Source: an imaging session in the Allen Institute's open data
# A small moving patch does not pop out in mouse visual cortex, but its motion survives a moving background

A small object moving against its background ought to be easy to see. In this mouse's visual cortex it caused no extra activity overall. The cells that preferred a lone patch of moving dots were suppressed by any background, whichever way it moved. Yet the patch was not lost: its direction could be read from the population as well with a background as without. And about 2% of cells, most of them in the deeper of two imaged planes, fired best when patch and background moved in particular, different directions.

Other signals were unevenly shared. Five cells supplied most of one area's preference for coherent motion. A handful in another area fired a burst when the patch vanished. And a slight fidget on the wheel raised cortical activity almost as much as a run.

## The circuit and the experiment

Primary visual cortex (V1) receives the retinal image through the thalamus and passes it to a ring of higher areas. Three of these were imaged together with V1: the lateromedial (LM), posteromedial (PM) and rostrolateral (RL) areas. Their excitatory neurons respond to a limited region of the scene, the receptive field, and are modulated by what surrounds it. Comparing the two is one way to separate an object's motion from the image flow caused by the animal's own movement.

The mouse was a seven-month-old male in the Allen Institute's OpenScope programme, head-fixed on a wheel, with no task. Its excitatory neurons carried the calcium indicator GCaMP6f. Each area was imaged about 11 times a second in an upper plane, near 170 µm, and a deep plane, near 275 µm. After removal of cells seen twice, 645 remained: 220 in V1, 161 in PM, 125 in LM and 139 in RL. "Activity" below means firing inferred from calcium; summed over an area, it is dominated by the cells with the largest signals. Cells were called tuned or selective at a threshold that 1% would pass by chance.

The mouse first saw small flashed gratings, large drifting gratings, and two minutes each of grey and black screen. Then came 51 minutes of moving dots, in 2,024 one-second trials separated by half-second gaps. Dots appeared in a small central patch alone, as a uniform field filling the screen, or as a patch moving against a background going another way. A black disc hid the background behind the patch, giving it an edge that the uniform field lacked. Coherence, the share of dots moving together, was 60% or 100%, with a few incoherent trials. To judge from the pupil's reflexes, the dots were bright on a dark screen.

Receptive fields could be mapped in about a fifth of cells. They scattered around a point about 10° from the patch's centre in V1 and LM, and about 24° away in PM. RL had too few to place. The patch was therefore a fair test mainly of V1 and LM.

## The patch does not pop out, but is not erased

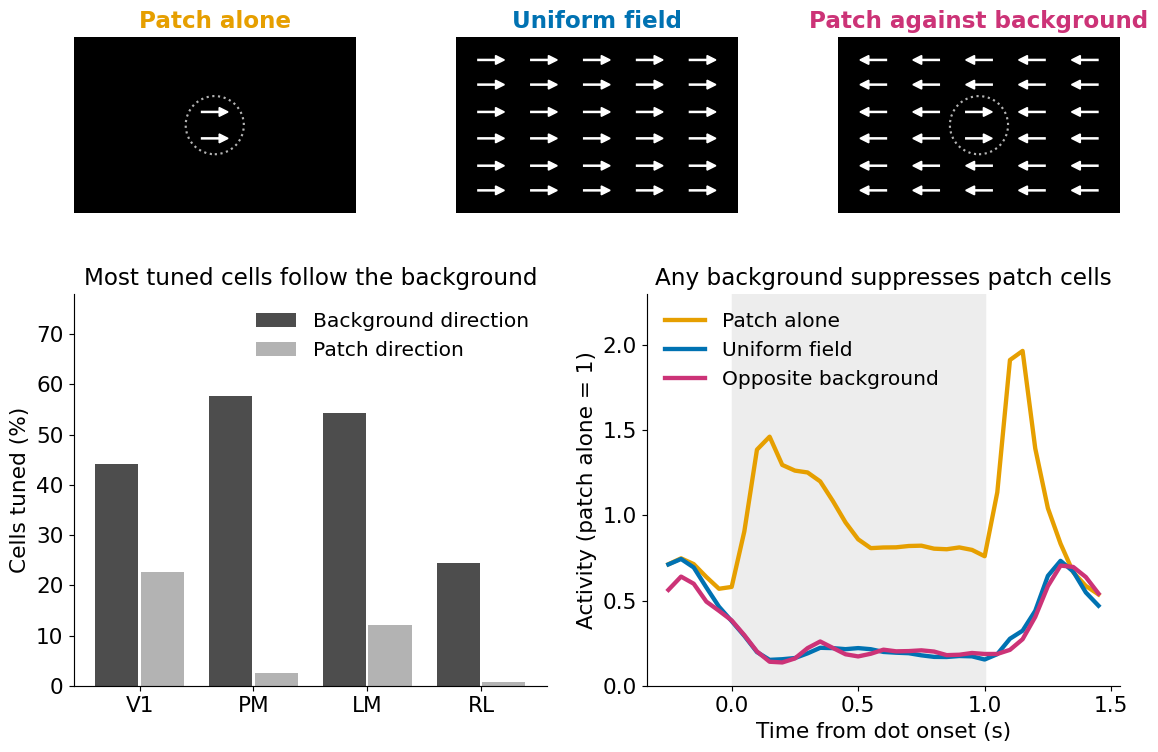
When both were on screen, 45% of cells were tuned to the background's direction and 11% to the patch's. Patch tuning was commonest in V1 (23%), less common in LM (12%) and near chance in PM and RL. On held-out trials, the population identified which of four ways the background moved 98% of the time. The eye drifted slightly with the background, but eye movements alone identified its direction on only 52% of trials.

A background this large is bound to reach more cells than a small patch, but it did not mask the patch. V1 identified the patch's direction on about a third of trials, against a chance level of 14%, whether the background was there (34%) or not (32%). LM scored 24% and 22%. The patch's motion was weakly represented even when it stood alone.

Conflict between the two motions added no activity. With the patch moving 135° or 180° away from the background, summed V1 activity was 0.97 times its level for uniform motion (95% interval 0.89–1.06), or about 0.8 times with every cell weighted equally. In LM the sum fell to 0.81 (0.73–0.91). Among single V1 cells, 33 preferred uniform motion and 8 preferred conflicting motion taken as a whole. What changed was which cells fired: for a given background, V1's pattern told conflicting from uniform motion on 87% of trials.

The mouse's superior colliculus, a midbrain visual centre, behaves differently when tested with gratings. Its most superficial excitatory cells are suppressed by a surround moving the same way and boosted by one moving the opposite way (Barchini and colleagues, 2018). The cortical cells here may pool like-directed motion over a region larger than the patch, so a conflicting patch removes part of their drive. The lack of a boost would fit the finding that mice are poor at picking out figures defined by opposing motion alone (Luongo and colleagues, 2023).

## Cells that prefer the lone patch are suppressed by any background

One cell in six (101) was more than twice as active for the patch alone as for a screen full of dots. Most were driven by the patch and not merely released by darkness: 74 were more than twice as active with it as on the black screen. Only 10 were detectably tuned to its direction. Such suppression was not the rule. Of roughly 280 cells whose activity rose when the patch appeared, three in ten were halved by a full screen, while about half did at least as well with it.

The suppressed cells are the ones that a contrary background might have set free, and it did not. On trials not used to pick them, a uniform field left them with 19% of their patch response. An oppositely moving background also left 19%, and a field of incoherent dots 17%. In V1 and LM the suppression was already at full strength 0.1–0.2 s after the dots appeared. Running did not lift it. The peak after the patch ends comes mostly from RL cells, described below.

These cells therefore report that something small stands alone, and say little about its motion. The likely mechanism is inhibition pooled over all directions. Somatostatin interneurons, which gather input from wide regions of cortex, are the usual candidate, although other work shows that local ones cannot explain size tuning by themselves (Dipoppa and colleagues, 2018). A screen full of dots is also brighter than a lone patch, so part of the suppression could arise in the retina.

## A few cells prefer one pairing of motions

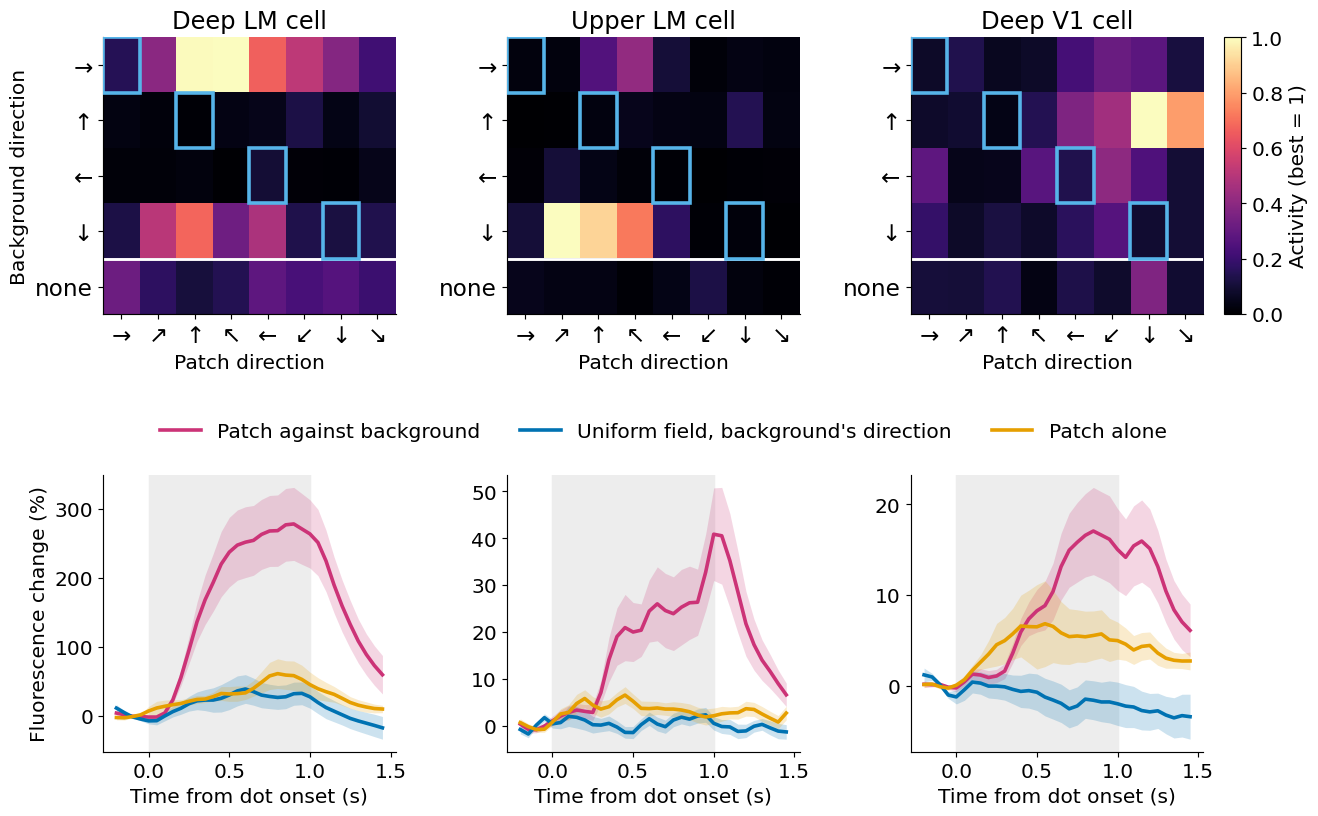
The upper panels show three of the clearest cells that did favour conflict, with uniform motion outlined in blue. The deep LM cell brightened by about 240% when the patch moved up and to the left over a rightward background. Uniform rightward motion gave 27%, and the patch alone 39%. The upper LM cell was almost silent unless the patch rose against a background, and fired most when that background fell.

Fifteen cells responded more to one pairing than to the patch alone or to uniform motion in either of its two directions. Shuffled trials yielded one such cell on average and never more than four. On held-out trials, a cell's chosen pairing evoked about 2.7 times the response to uniform motion and roughly 10 times the response to the patch alone. The preference remained when the mouse sat still. In 13 of the 15, the two directions differed by 135° or 180°.

Ten lay in V1, four in LM and one in PM. Within V1 and LM they made up 10 of 102 deep cells but only 4 of 243 upper cells. Deep cells fire more, which makes any preference easier to detect, but the imbalance persisted among the more active cells (10 of 70 against 2 of 77).

Not all fifteen are true detectors of relative motion. Four responded about as well to incoherent dots and may simply like a mixture of directions. Only five, three in LM and two in V1, responded more than twice as strongly to their pairing as to incoherent dots or any uniform motion. The patch's edge may also contribute, although most of the fifteen cared which way the patch moved. Twelve other cells showed the reverse preference, firing best when patch and background agreed.

Cortex thus holds a signal for relative motion that its average activity hides. A plausible guess is that each such cell receives two direction-tuned inputs from neighbouring parts of the scene and crosses threshold only when both are active. It would then signal one kind of motion border, and not objects in general. Alternatively, it may be driven by the background and inhibited by matching motion in the centre. The patch never changed position and the background never appeared around an empty centre, so this session cannot settle the matter.

## LM favours coherent motion, largely through five cells

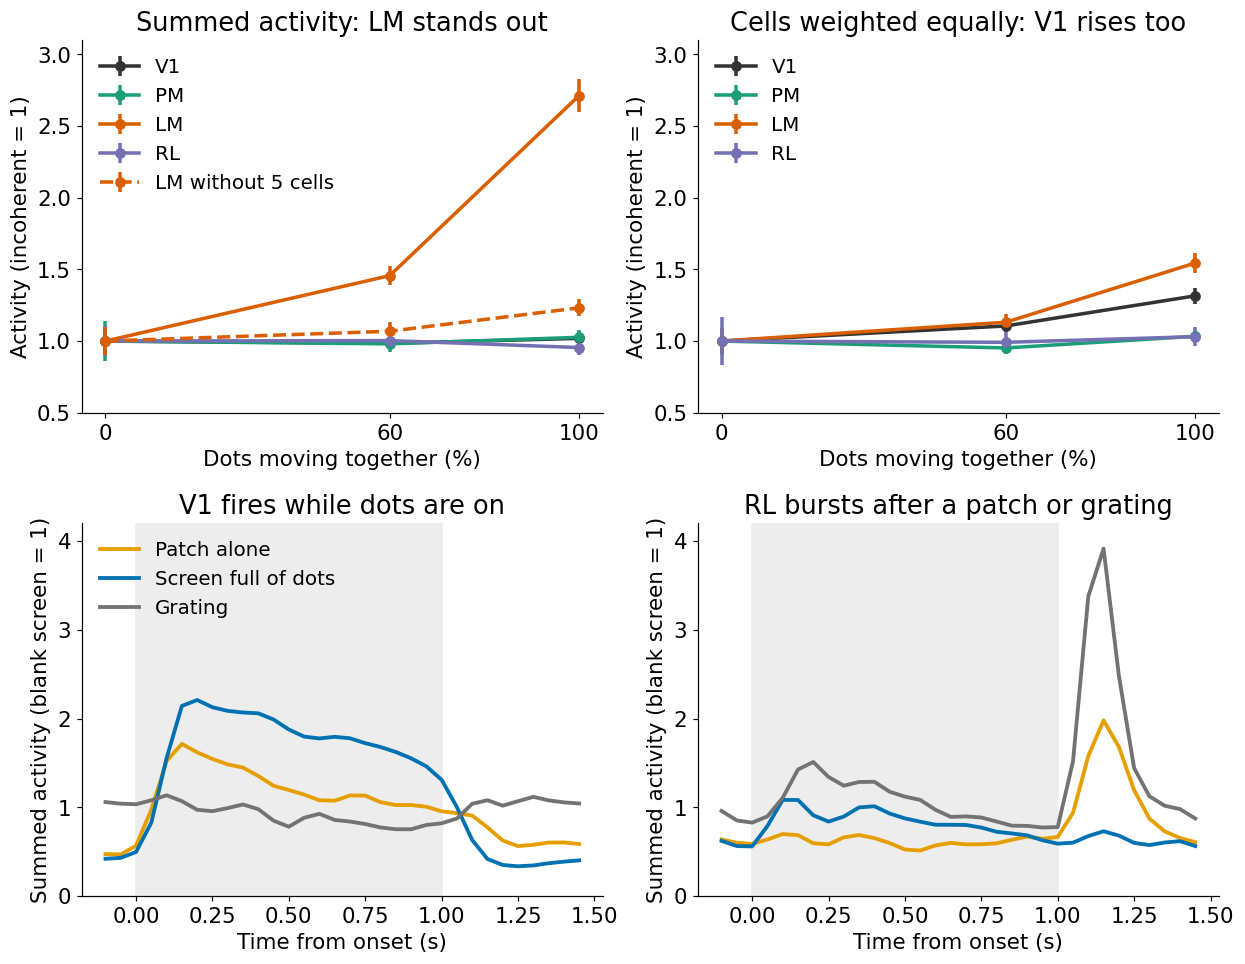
Summed LM activity was 2.7 times higher for a fully coherent field than for incoherent dots (interval 2.2–3.4). The ratio was about 1.0 in V1, PM and RL.

Five of LM's 125 cells supplied 88% of its increase, and 45% of all its summed activity under fully coherent screens. They were almost silent for incoherent dots, giving 6% or less of their best response. At 60% coherence they still gave only 11–59%. Without them, LM's ratio fell to 1.2. Their share of the spikes is less certain, because a dim resting glow inflates a cell's apparent activity; scaling each cell by its own noise gave LM a ratio of 1.9.

The preference was wider than those five, and wider than LM. With every cell weighted equally, the ratio was 1.5 in LM (1.3–1.9) and 1.3 in V1 (1.15–1.5), and stayed near 1.0 in PM and RL. Raising coherence from 60% to 100% increased activity in 30 LM cells and lowered it in 3; in the larger V1 sample the counts were 28 and 9. In direction-tuned V1 cells, coherence at least doubled the response in the preferred direction and reduced it in the opposite one. V1's sum stayed flat because a few very active cells preferred incoherent dots. Leaving out just one raised it to 1.2.

LM still led on other measures. The response of the neuropil, the mesh of axons and dendrites between cells, grew by 25% from incoherent to coherent dots in LM and not at all in V1. A hundred LM cells identified background direction on 91% of trials, against 83% for PM, 68% for V1 and 54% for RL.

This ranking is unexpected. Across many mice, Sit and Goard (2020) found stronger coherent-motion responses in PM than in V1 or LM. They also found that such responses vary across the visual field, so one small site in LM need not represent the area. The steep dependence on coherence suggests cells that pool many like-tuned inputs behind a high threshold, or that are inhibited by dots moving the wrong way.

## A few RL cells respond when the stimulus goes away

RL was the area least engaged by the dots, and the lone patch barely changed its activity. But when the patch disappeared, RL produced a burst that peaked about 0.15 s later. Summed activity in the burst was 2.5 times that during the second half of the stimulus. The end of a drifting grating produced a similar burst (2.6 times), and the end of a full screen of dots did not (0.9 times). After the patch, PM showed a smaller burst (1.7 times), while V1 activity simply fell. LM produced one after gratings (2.3 times).

Across all areas, 56 cells responded to the patch's disappearance, only about a quarter of them in RL. Eighteen of the 56 also responded at the end of gratings, where chance predicts about six. Since the gratings had been shown minutes earlier and looked quite different, this points to a property of the cells.

RL's burst again rested on few neurons, and its median cell hardly changed (1.1 times). Removing the five strongest contributors cut the burst to 1.4 times for the patch and abolished it for gratings. These cells may rebound from inhibition, or may receive input that signals abrupt change. Neither idea explains why a full screen of dots largely failed to trigger them.

## A fidget does nearly as much as a run

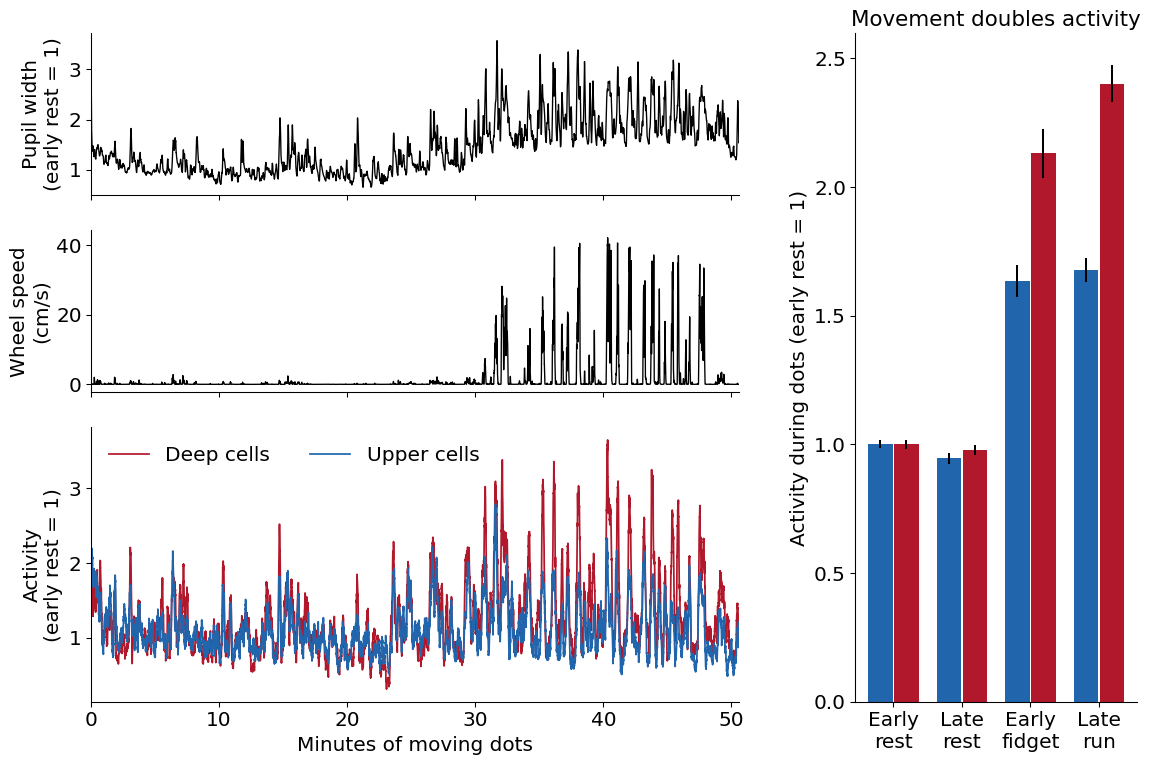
The mouse sat almost still for the first 26 minutes of dots. From about minute 30 it ran in short bouts, for roughly a quarter of the time. Even at rest between bouts, its pupil was now 67% wider than before.

That lasting change did not raise activity. Summed activity in late rest was 0.96 times that in early rest (0.90–1.02), and with cells weighted equally it fell by a fifth. Movement did raise it. Running, at a median of 14 cm/s, multiplied summed activity by 2.1. Early fidgets, which rocked the wheel at under 1 cm/s on a typical trial and went nowhere, multiplied it by 1.8. They did so with a pupil narrower than during late rest.

Running excited 31% of cells and suppressed 7%. The median cell gained only 1.3-fold with running and 1.2-fold with a fidget, so the doubling comes from a strongly driven minority. In two areas that minority was mainly deep. Summed deep activity gained 3.1-fold in LM and 2.9-fold in PM, against 1.4-fold and 1.5-fold in the plane above, although the typical cell in these areas showed no reliable depth difference. V1 gained a little under twofold at both depths, and in RL the upper plane gained more. Movement of the tissue is an unlikely cause, because nearly silent cells changed brightness by only 0.4% during running.

Acetylcholine is a plausible mediator. Cholinergic axons in visual cortex signal locomotion in an on-or-off manner and enhance responses in layer 5 more than in layer 2/3 (Yogesh and Keller, 2024). It was not measured here, and the patchy depth difference counts against a simple version of the idea. Nor was pupil-linked arousal irrelevant. Within early rest, activity was 22% higher on the third of trials with the widest pupil than on the third with the narrowest. Slow adaptation may have masked a similar gain late in the session.

## Cells change their strength but keep their direction

Within a trial, the response to a screen of dots peaked at 0.2 s in V1 and 0.4 s in LM and PM. It sagged by 25–30% before the dots ended, perhaps partly because the pupil was constricting. No direction-specific adaptation was detectable across the half-second gap. Tuned cells responded 0.97 times as strongly after a trial in the same direction as after one in the opposite direction (0.89–1.05).

Over the session, the steady total concealed changes in single cells, mostly losses. Of 162 cells that preferred a full screen of dots, 31 lost more than half their resting response between the early and late periods, and 5 more than doubled it. Hardly any changed that much between interleaved sets of trials. Adaptation, the change in state and a slight shift of focus could all contribute.

Direction preferences held throughout. Early and late tuning curves had a median correlation of 0.91, close to the 0.95 between interleaved trials. A readout of background direction learned during early rest was still 92% correct during late running. Time and movement seem to scale a cell's response while leaving the inputs that set its preference intact.

## Sparse firing, with and without a stimulus

A screen of dots evoked a clear calcium transient in only 4% of cells on an average trial. The most active tenth of cells supplied 60% of the activity. Transients probably reflect bursts of spikes, so these figures understate weaker firing.

The two depths held visibly different cells. Deep cell bodies were larger (16 against 13 µm across). Their transients were more frequent (a median of 2.3 against 0.9 a minute) and longer (0.52 against 0.40 s at half height), with a similar typical size of about 70% above baseline. The difference in duration held in all four areas and among cells matched for rate. Such large, scattered, active neurons resemble layer 5 cells more than their nominal depth suggests, but their layer is unconfirmed.

Without a stimulus the cortex was only modestly quieter. Cells averaged 1.3 transients a minute on the grey screen and 1.4 on the black, against 1.9 during the early period of dots. Cells that were active on blank screens tended to be active with dots too (rank correlation 0.49).

Spontaneous coupling between cells in one area was weak, with a mean correlation of 0.02. It bore little relation to whether two cells liked the same stimuli (r = 0.07; shuffles reached about 0.05). It better predicted whether they later fluctuated together from trial to trial (r = 0.24; shuffles about 0.07), even after allowing for wheel movement and pupil size. Four minutes of blank screen give only a rough estimate, but what spontaneous and evoked activity share here looks more like common input of unknown origin than a rehearsal of motion patterns.

## What one session can say

All of this comes from one mouse and one small site in each area, and the intervals describe variation across trials, not across animals. The survival of the patch's direction signal, the direction-blind suppression of cells that prefer the lone patch, and the rise in activity with movement each rest on many cells and trials. The relative-motion cells, LM's coherence cells and RL's offset cells are reliable as individuals but few in number. Whether they cluster in the same areas and depths in other mice remains open.

